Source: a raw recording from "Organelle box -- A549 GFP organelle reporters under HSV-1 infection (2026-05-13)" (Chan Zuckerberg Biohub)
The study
Live A549 human lung adenocarcinoma cells, each well carrying one GFP-tagged organelle marker, were left uninfected or infected with mCherry-tagged herpes simplex virus 1 (HSV-1) at MOI 3 and imaged on a spinning-disk confocal every 3 h. The collection covers eight markers, so that organelles can be compared with and without infection.

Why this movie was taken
It is one of 9 uninfected control fields for the RAB11A marker (16 infected fields are in well C5). Nobody chose it for what it shows, and it may be uneventful. Four panels show one field: top left, GFP-RAB11A (recycling endosomes), a maximum projection that may not span the cells' whole depth; top right, label-free phase, one plane; bottom left, the virus's mCherry channel, one plane, no virus added to this well; bottom right, Hoechst (DNA), one plane. There are 8 frames, at 0 to 21 h after virus was added to the infected wells; 0.352 µm per pixel. Fluorescence has fixed contrast and gamma 0.7; the brightest parts can saturate. Bleaching, drift and focus are uncorrected. Cells can move, divide or detach unseen between frames. Fields of one well may overlap and are not independent replicates.

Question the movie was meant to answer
Without virus, do the RAB11A signal, the cells and their nuclei change over 21 h, and if so how?

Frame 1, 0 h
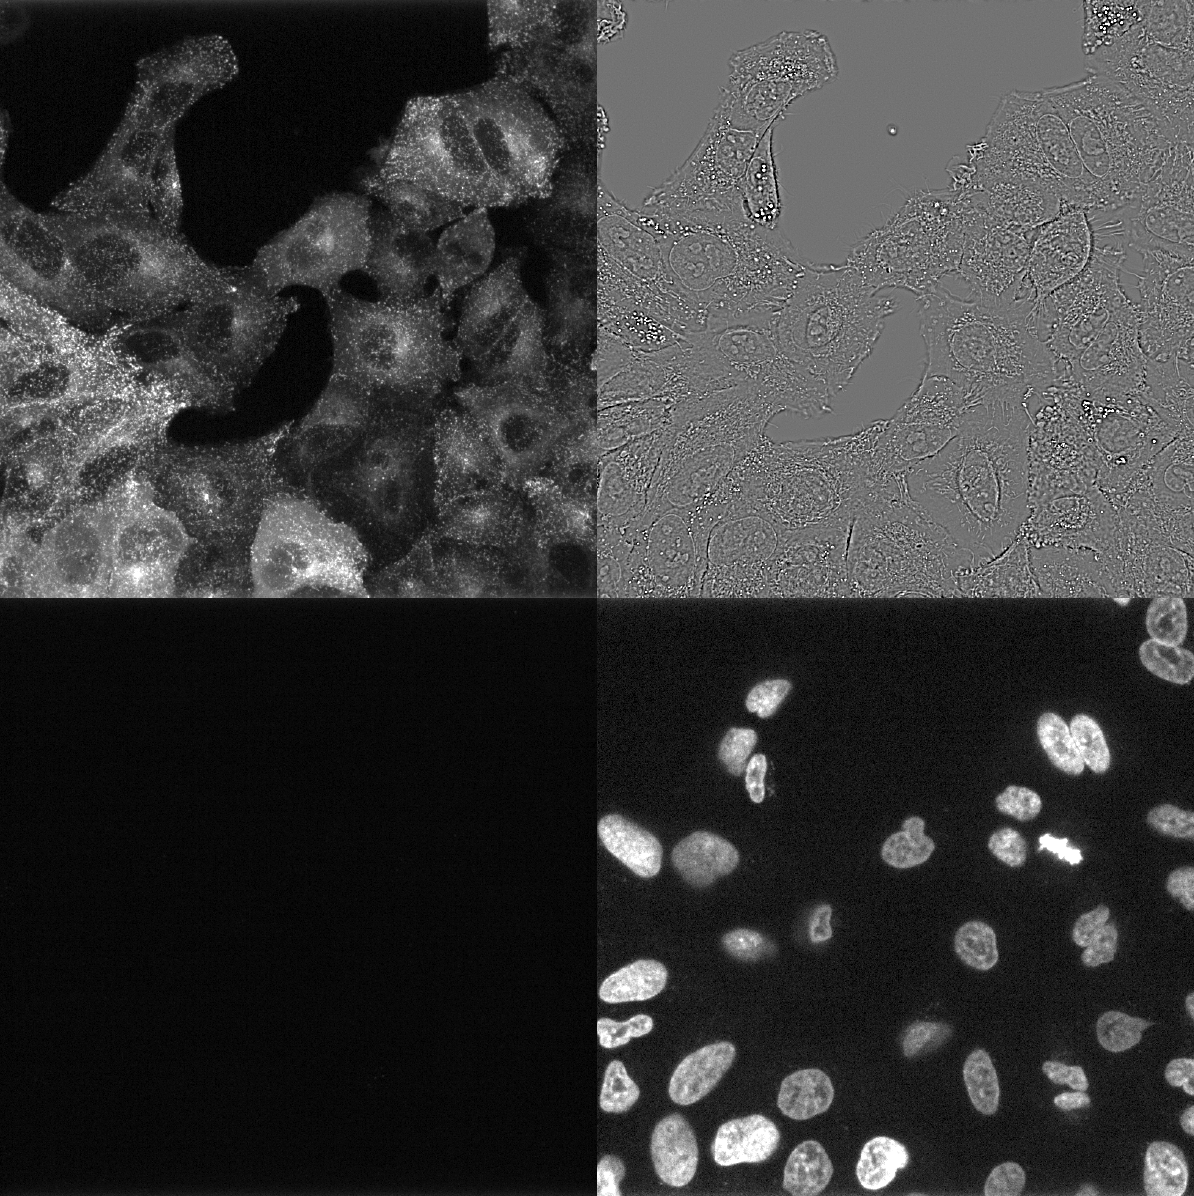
These A549 cells, a lung adenocarcinoma line, form a spread epithelial sheet that borders bare substrate, and each carries GFP-RAB11A. RAB11A is a small GTPase on recycling endosomes. From other work, it cycles between GTP- and GDP-bound states and recruits motor adaptors and tethers that return internalised receptors and integrins to the plasma membrane, often through a compartment near the centrosome. HSV-1 takes its envelope from recycling endocytic membranes, a step that needs Rab11 among other Rabs (PMC8262985), so this uninfected well shows how far the compartment changes without virus.

At the start the culture looks healthy and growing. RAB11A marks many small puncta across the cytoplasm, plus a brighter patch beside the nucleus in several cells, consistent with peripheral carriers and a pericentrosomal recycling compartment; nuclei exclude much of the signal. A hazy component probably combines cytosolic RAB11A with out-of-focus vesicles. Brightness differs greatly between neighbours, probably reflecting expression level more than recycling activity.

Most nuclei are in interphase, with textured chromatin and visible nucleoli; several are lobed or indented, as is common in cancer lines. One cell is dividing: its chromosomes form a compact metaphase-like plate, and its RAB11A signal is fairly diffuse. At lower right, two small, flattened nuclei lie parallel, about 10 µm apart, each with a RAB11A patch on its outer face. They are probably sisters just out of mitosis, with recycling endosomes gathered on the old spindle-pole sides. The virus channel is dark, as expected.

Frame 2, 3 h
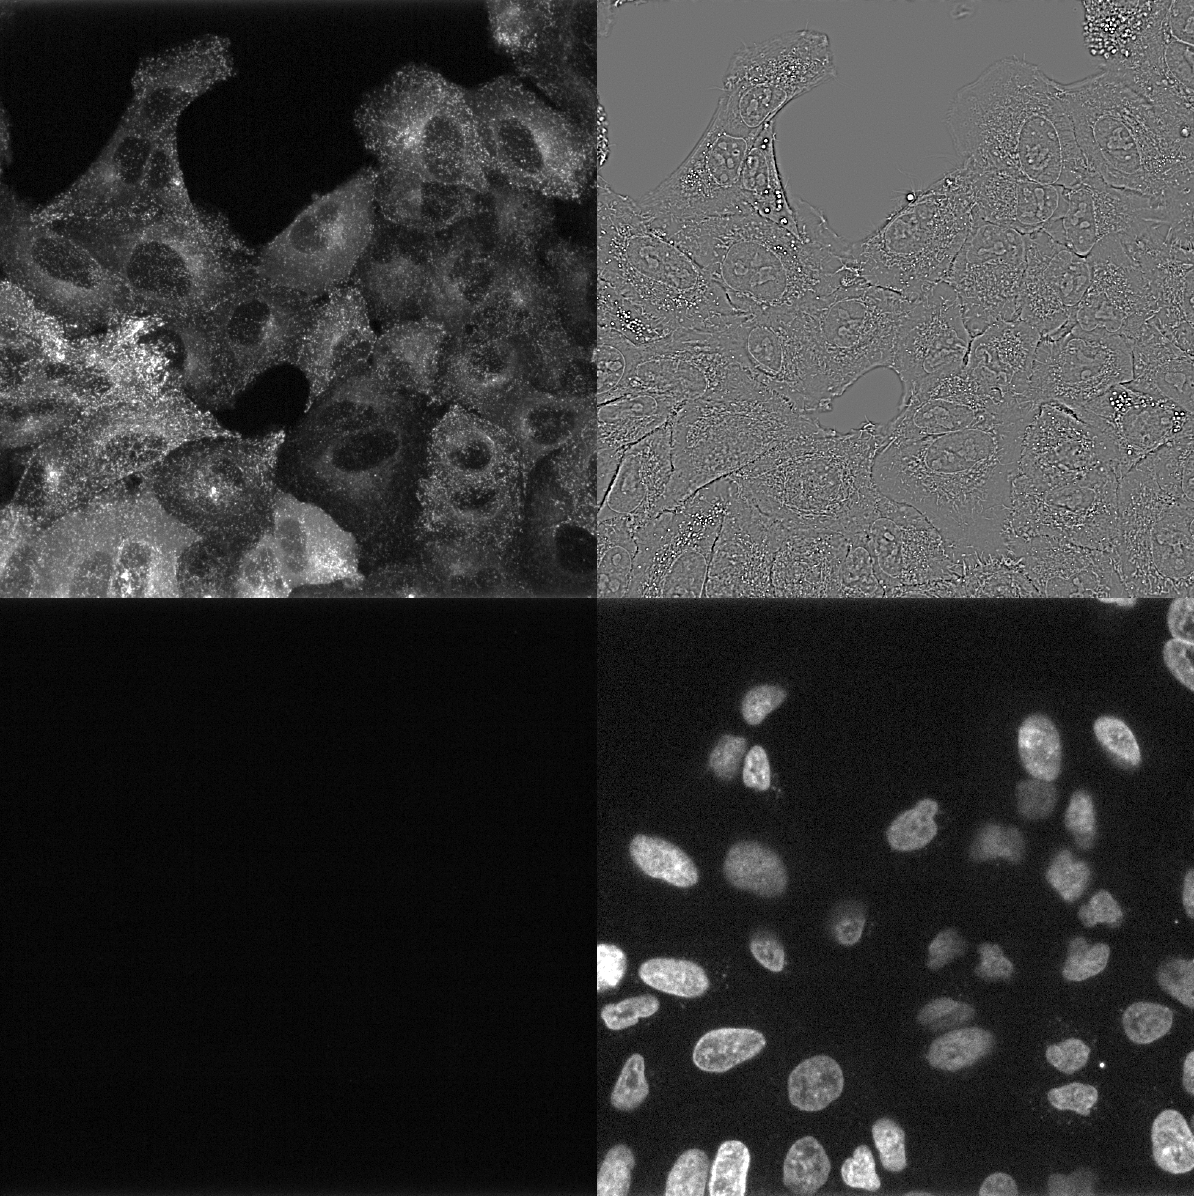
The uninfected sheet keeps spreading, closing its gaps and dividing. The crescent of bare substrate inside it has shrunk to a small oval as bordering cells moved in. At the upper free edge, two cells with touching nuclei have drawn apart, and one has extended a broad, thin lamella onto open substrate. Its brightest RAB11A patch lies beside the nucleus on the side facing that edge. In other migrating cells, RAB11A returns integrins to the surface and supports protrusion, so this placement may help it advance, but one position cannot show that.

The metaphase plate is gone, and small, irregular interphase nuclei now lie near its former site. That cell has probably finished dividing, although a 3 h gap and moving neighbours leave the daughters uncertain. A clearer division lies in the RAB11A-bright cells at the lower edge: two nuclei of about 180 µm² replace one of about 290 µm², sharing its strong Hoechst signal. The flattened sister nuclei at lower right have moved to about 16 µm apart and swollen as they re-enter interphase, and the RAB11A patches on their outer faces have spread into scattered puncta.

Elsewhere RAB11A remains punctate and perinuclear, with similar cell-to-cell differences, so movement and division have rearranged the cells more than the compartment. The virus channel stays dark.

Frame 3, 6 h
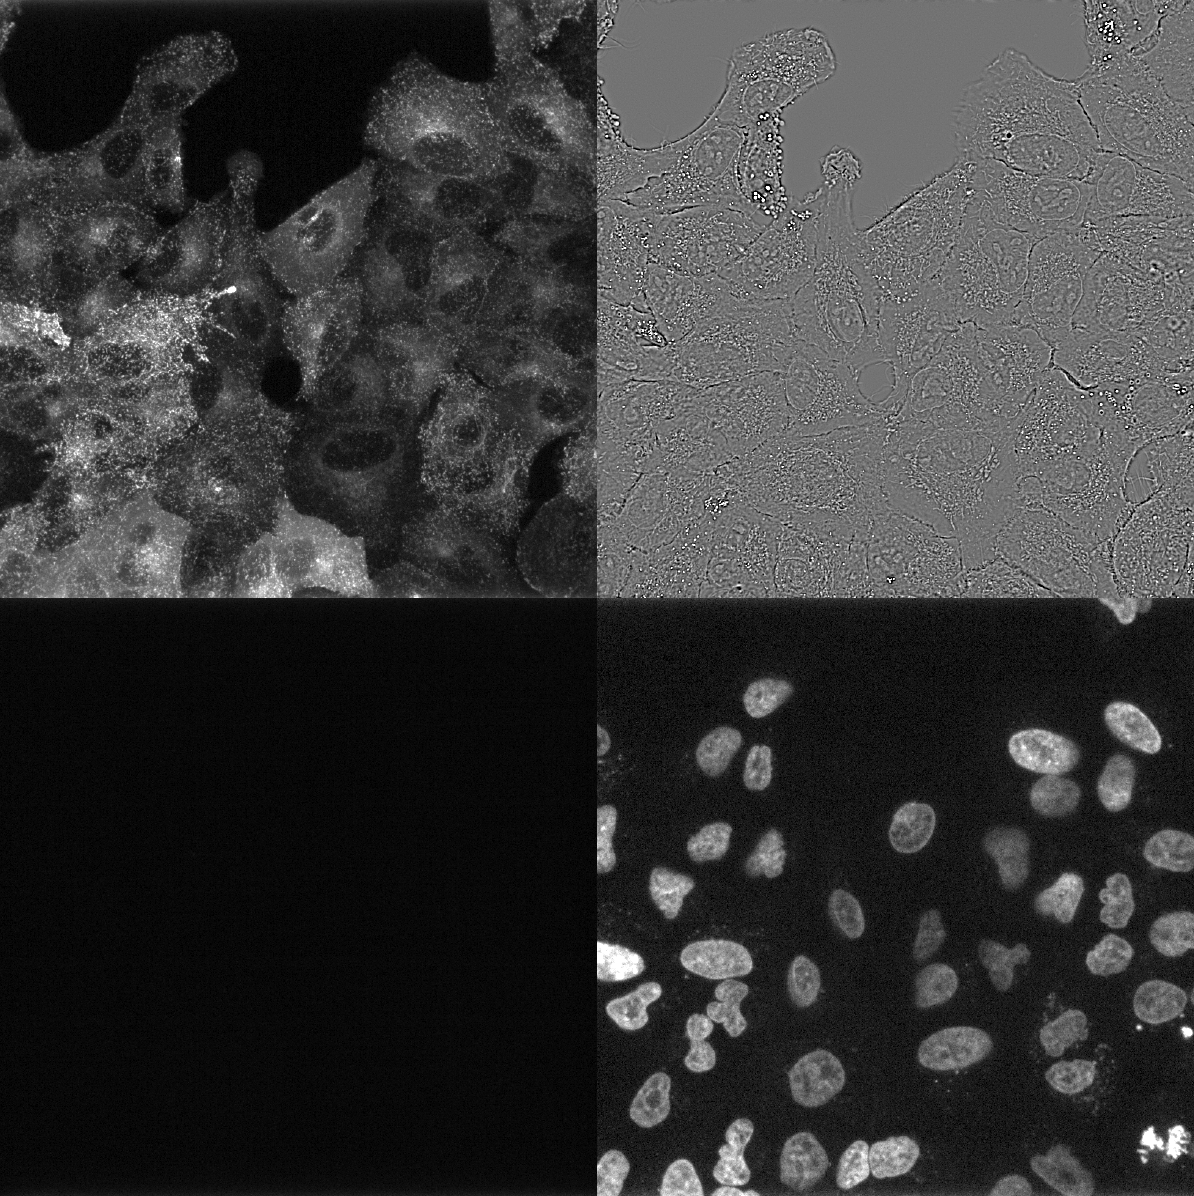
The sheet is proliferating as well as spreading. Near the lower right edge, a cell has entered mitosis: its DNA is condensed into two bright, ragged clumps, its body has rounded, and its RAB11A is dim and diffuse, without a perinuclear patch. Prometaphase and early separation are both possible. In other cells, RAB11 vesicles redistribute toward spindle poles in mitosis, but that is not resolved here. Rounding probably opened the new gap beside it.

On the left, smaller, lobed nuclei have replaced at least two large oval ones, consistent with divisions completed between frames. Such irregular shapes may reflect recent nuclear reassembly, though crowding and migration could contribute.

The inner gap keeps shrinking, and a cell at the upper notch has extended a narrow stalk with a rounded, RAB11A-containing tip onto bare substrate. One neighbour's recycling compartment has become brighter and elongated beside its nucleus; elsewhere RAB11A remains punctate and perinuclear, without a sheet-wide shift. The virus channel stays dark.

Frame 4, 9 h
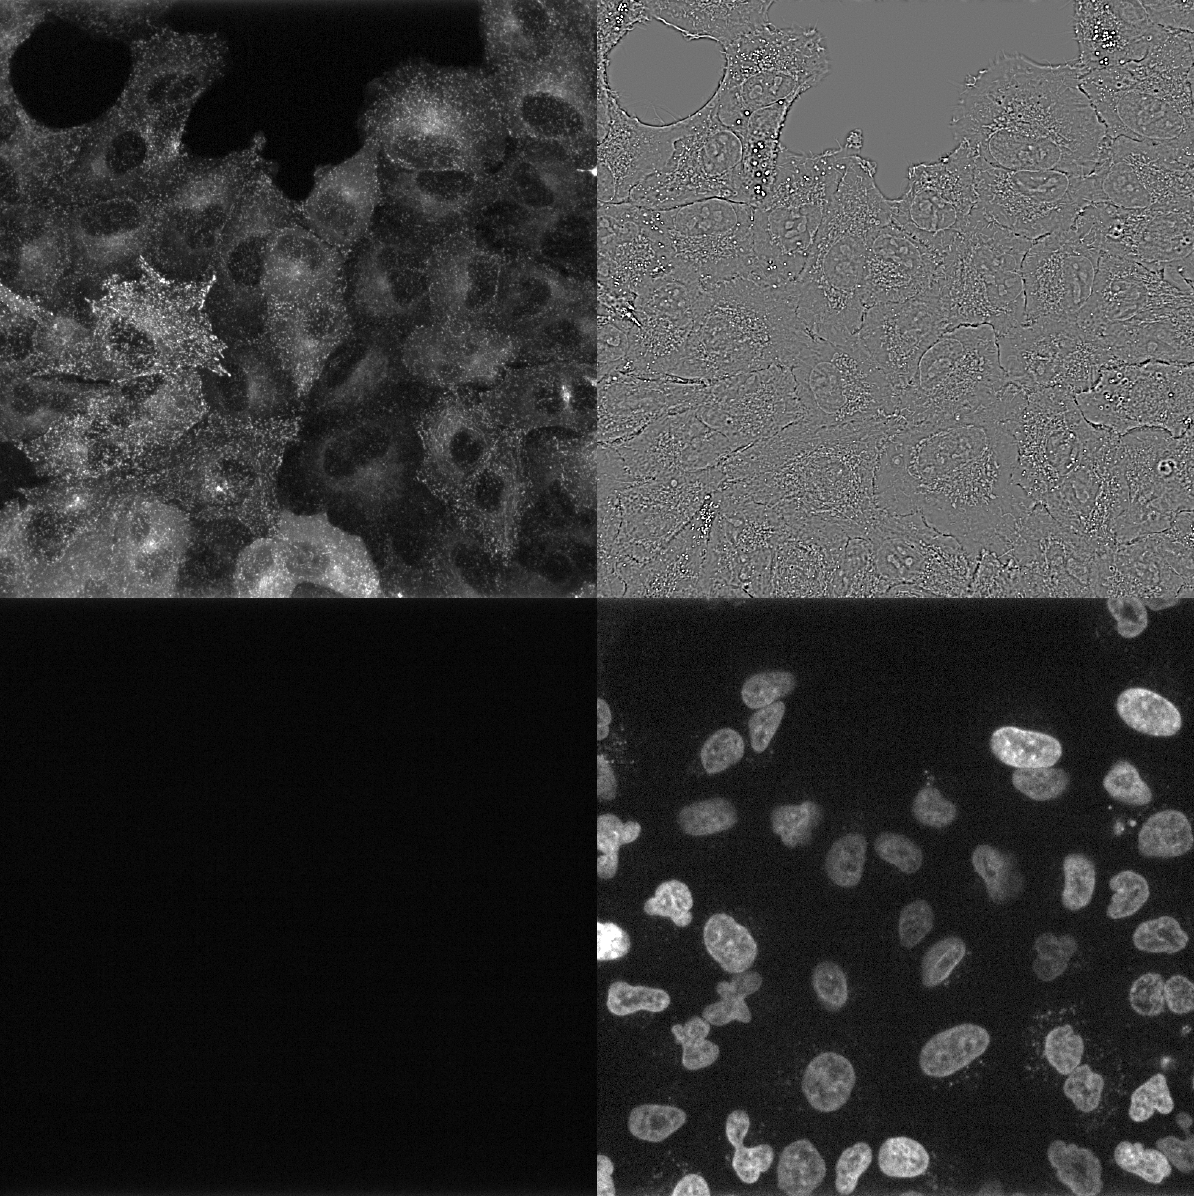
The uninfected sheet keeps proliferating and sealing its gaps. The condensed chromosomes at lower right are gone; small interphase nuclei lie there among flattened cells, so that mitosis has probably finished, and the gap beside it has filled. Nearby, two small, touching nuclei occupy the site of one larger nucleus, with a bright RAB11A cluster between them. In other cells, RAB11 endosomes gather near the midbody and help complete abscission; this could be that, or two pericentrosomal compartments facing each other, or a binucleate cell. At the upper notch, two smaller nuclei have replaced the oval one in the cell with the elongated recycling compartment, suggesting another division.

The inner oval gap has closed, and spreading cells have bridged the upper-left bay, enclosing a round hole. The stalk has shortened to a nub as the margin advanced. One bright cell on the left has drawn in to a spiky, punctate margin, probably retracting. Elsewhere RAB11A remains punctate and perinuclear; the virus channel stays dark.

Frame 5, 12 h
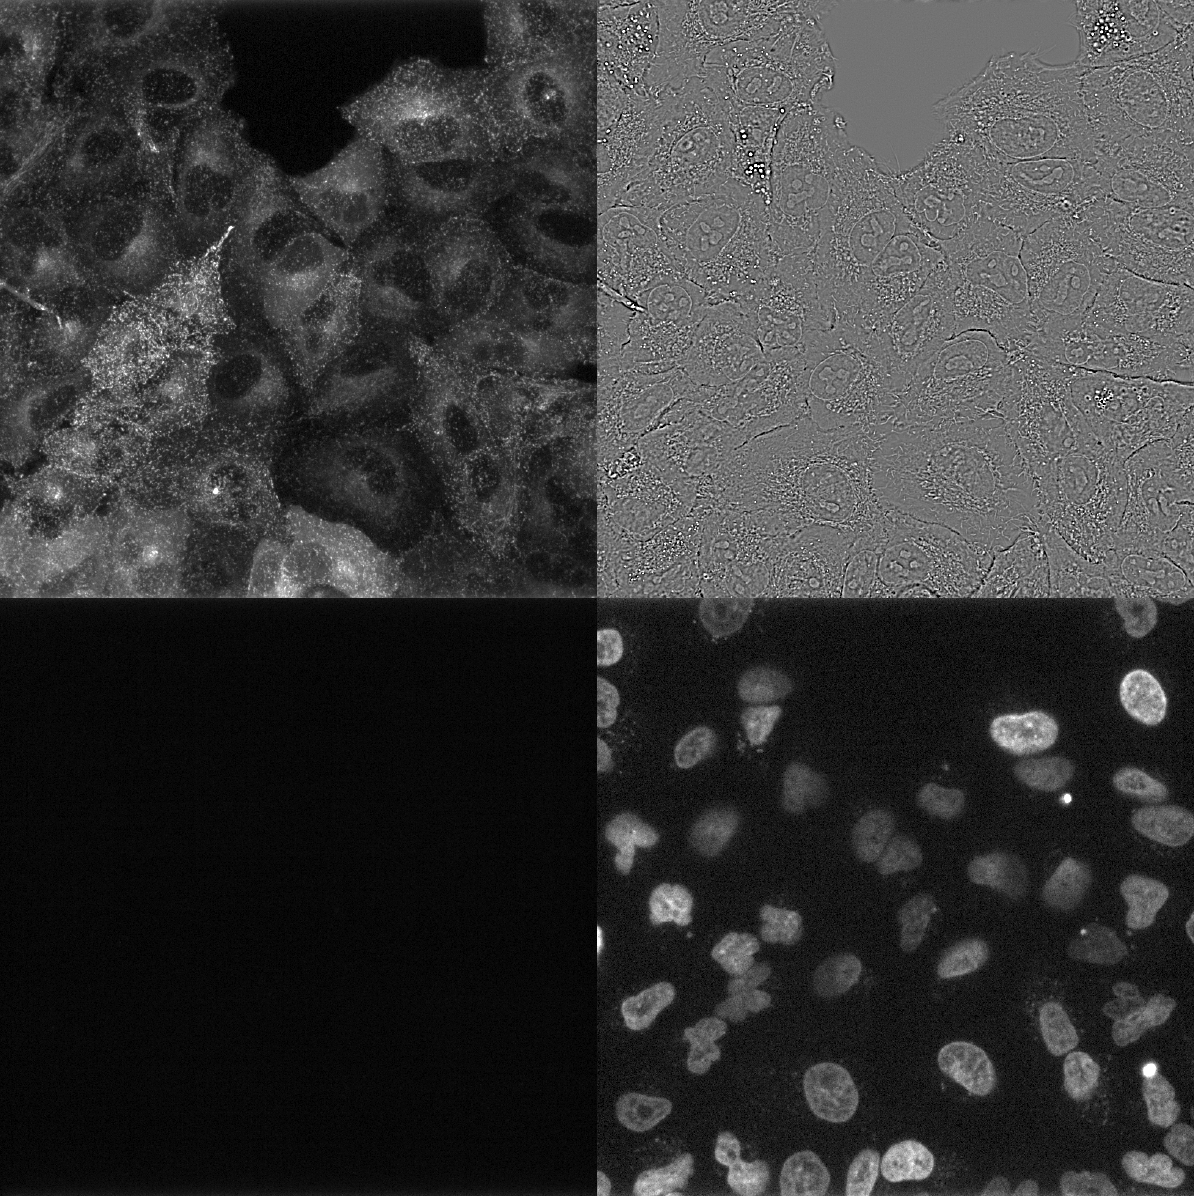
The uninfected sheet has sealed the round hole at upper left, and its left margin has advanced, narrowing the remaining bay. The bright, spiky cell on the left probably divided: two smaller, lobed nuclei now lie where its single large oval nucleus was, within the same RAB11A-rich area. Its drawing-in at 9 h may therefore have been pre-mitotic rather than simple retraction, although no mitotic figure was caught. The bright area now tapers into a thin process, and its RAB11A remains densely punctate, suggesting the compartment has re-formed or persisted.

The RAB11A cluster between the paired nuclei at right has gone. A transient midbody pool would fit, but so would dispersal or movement of the cells.

Two small, intensely Hoechst-positive bodies on the right may be apoptotic fragments, though no cell is seen dying. Central nuclei look dimmer and smoother, probably from focus rather than chromatin change. Elsewhere RAB11A keeps its puncta and juxtanuclear foci; the virus channel stays dark.

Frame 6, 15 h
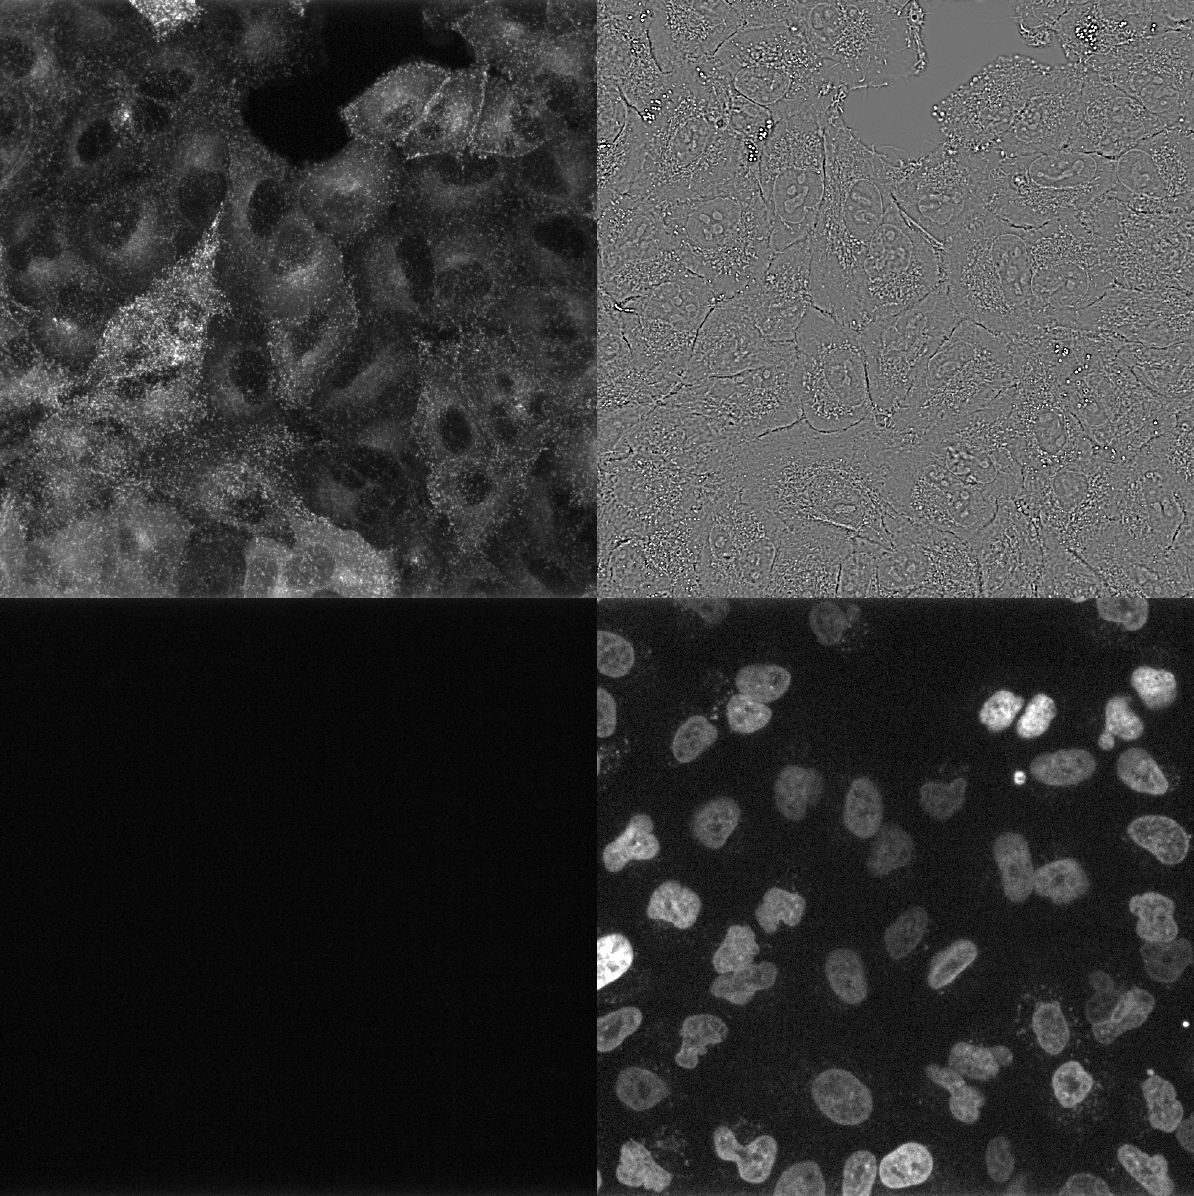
The uninfected sheet is still dividing and moving in on its last open substrate. Beside the upper notch, two neighbouring cells have divided in the same 3 h window; they are the pair whose nuclei touched at the start. In one, compact, strongly Hoechst-stained sisters of about 150 µm² replace a nucleus of nearly 300 µm². In the other, two nuclei, one with a small bud, replace one of about 260 µm². The starting pair were probably themselves sisters, so shared cell-cycle timing would explain the match. Bright RAB11A-lined borders now run between the compact sisters and between the two families. RAB11A vesicles may be delivering membrane to new contacts, though overlapping cell edges would also look bright.

In the large, RAB11A-poor cell at lower centre, one smooth oval nucleus has become a lobed nucleus with a small bud and a dumbbell-shaped body beside it. This looks like a recent division with uneven chromosome packaging; phase shows no clear border, so completion of cytokinesis cannot be judged.

The left margin has spread a broad, RAB11A-dim sheet across the notch, leaving a narrower channel, and a strongly RAB11A-positive cell has entered view at the top.

Sharp juxtanuclear RAB11A foci have faded in several lower-left cells while puncta remain, suggesting local dispersal or a change of focus. The bright, tapered cell keeps its dense puncta. The virus channel stays dark.

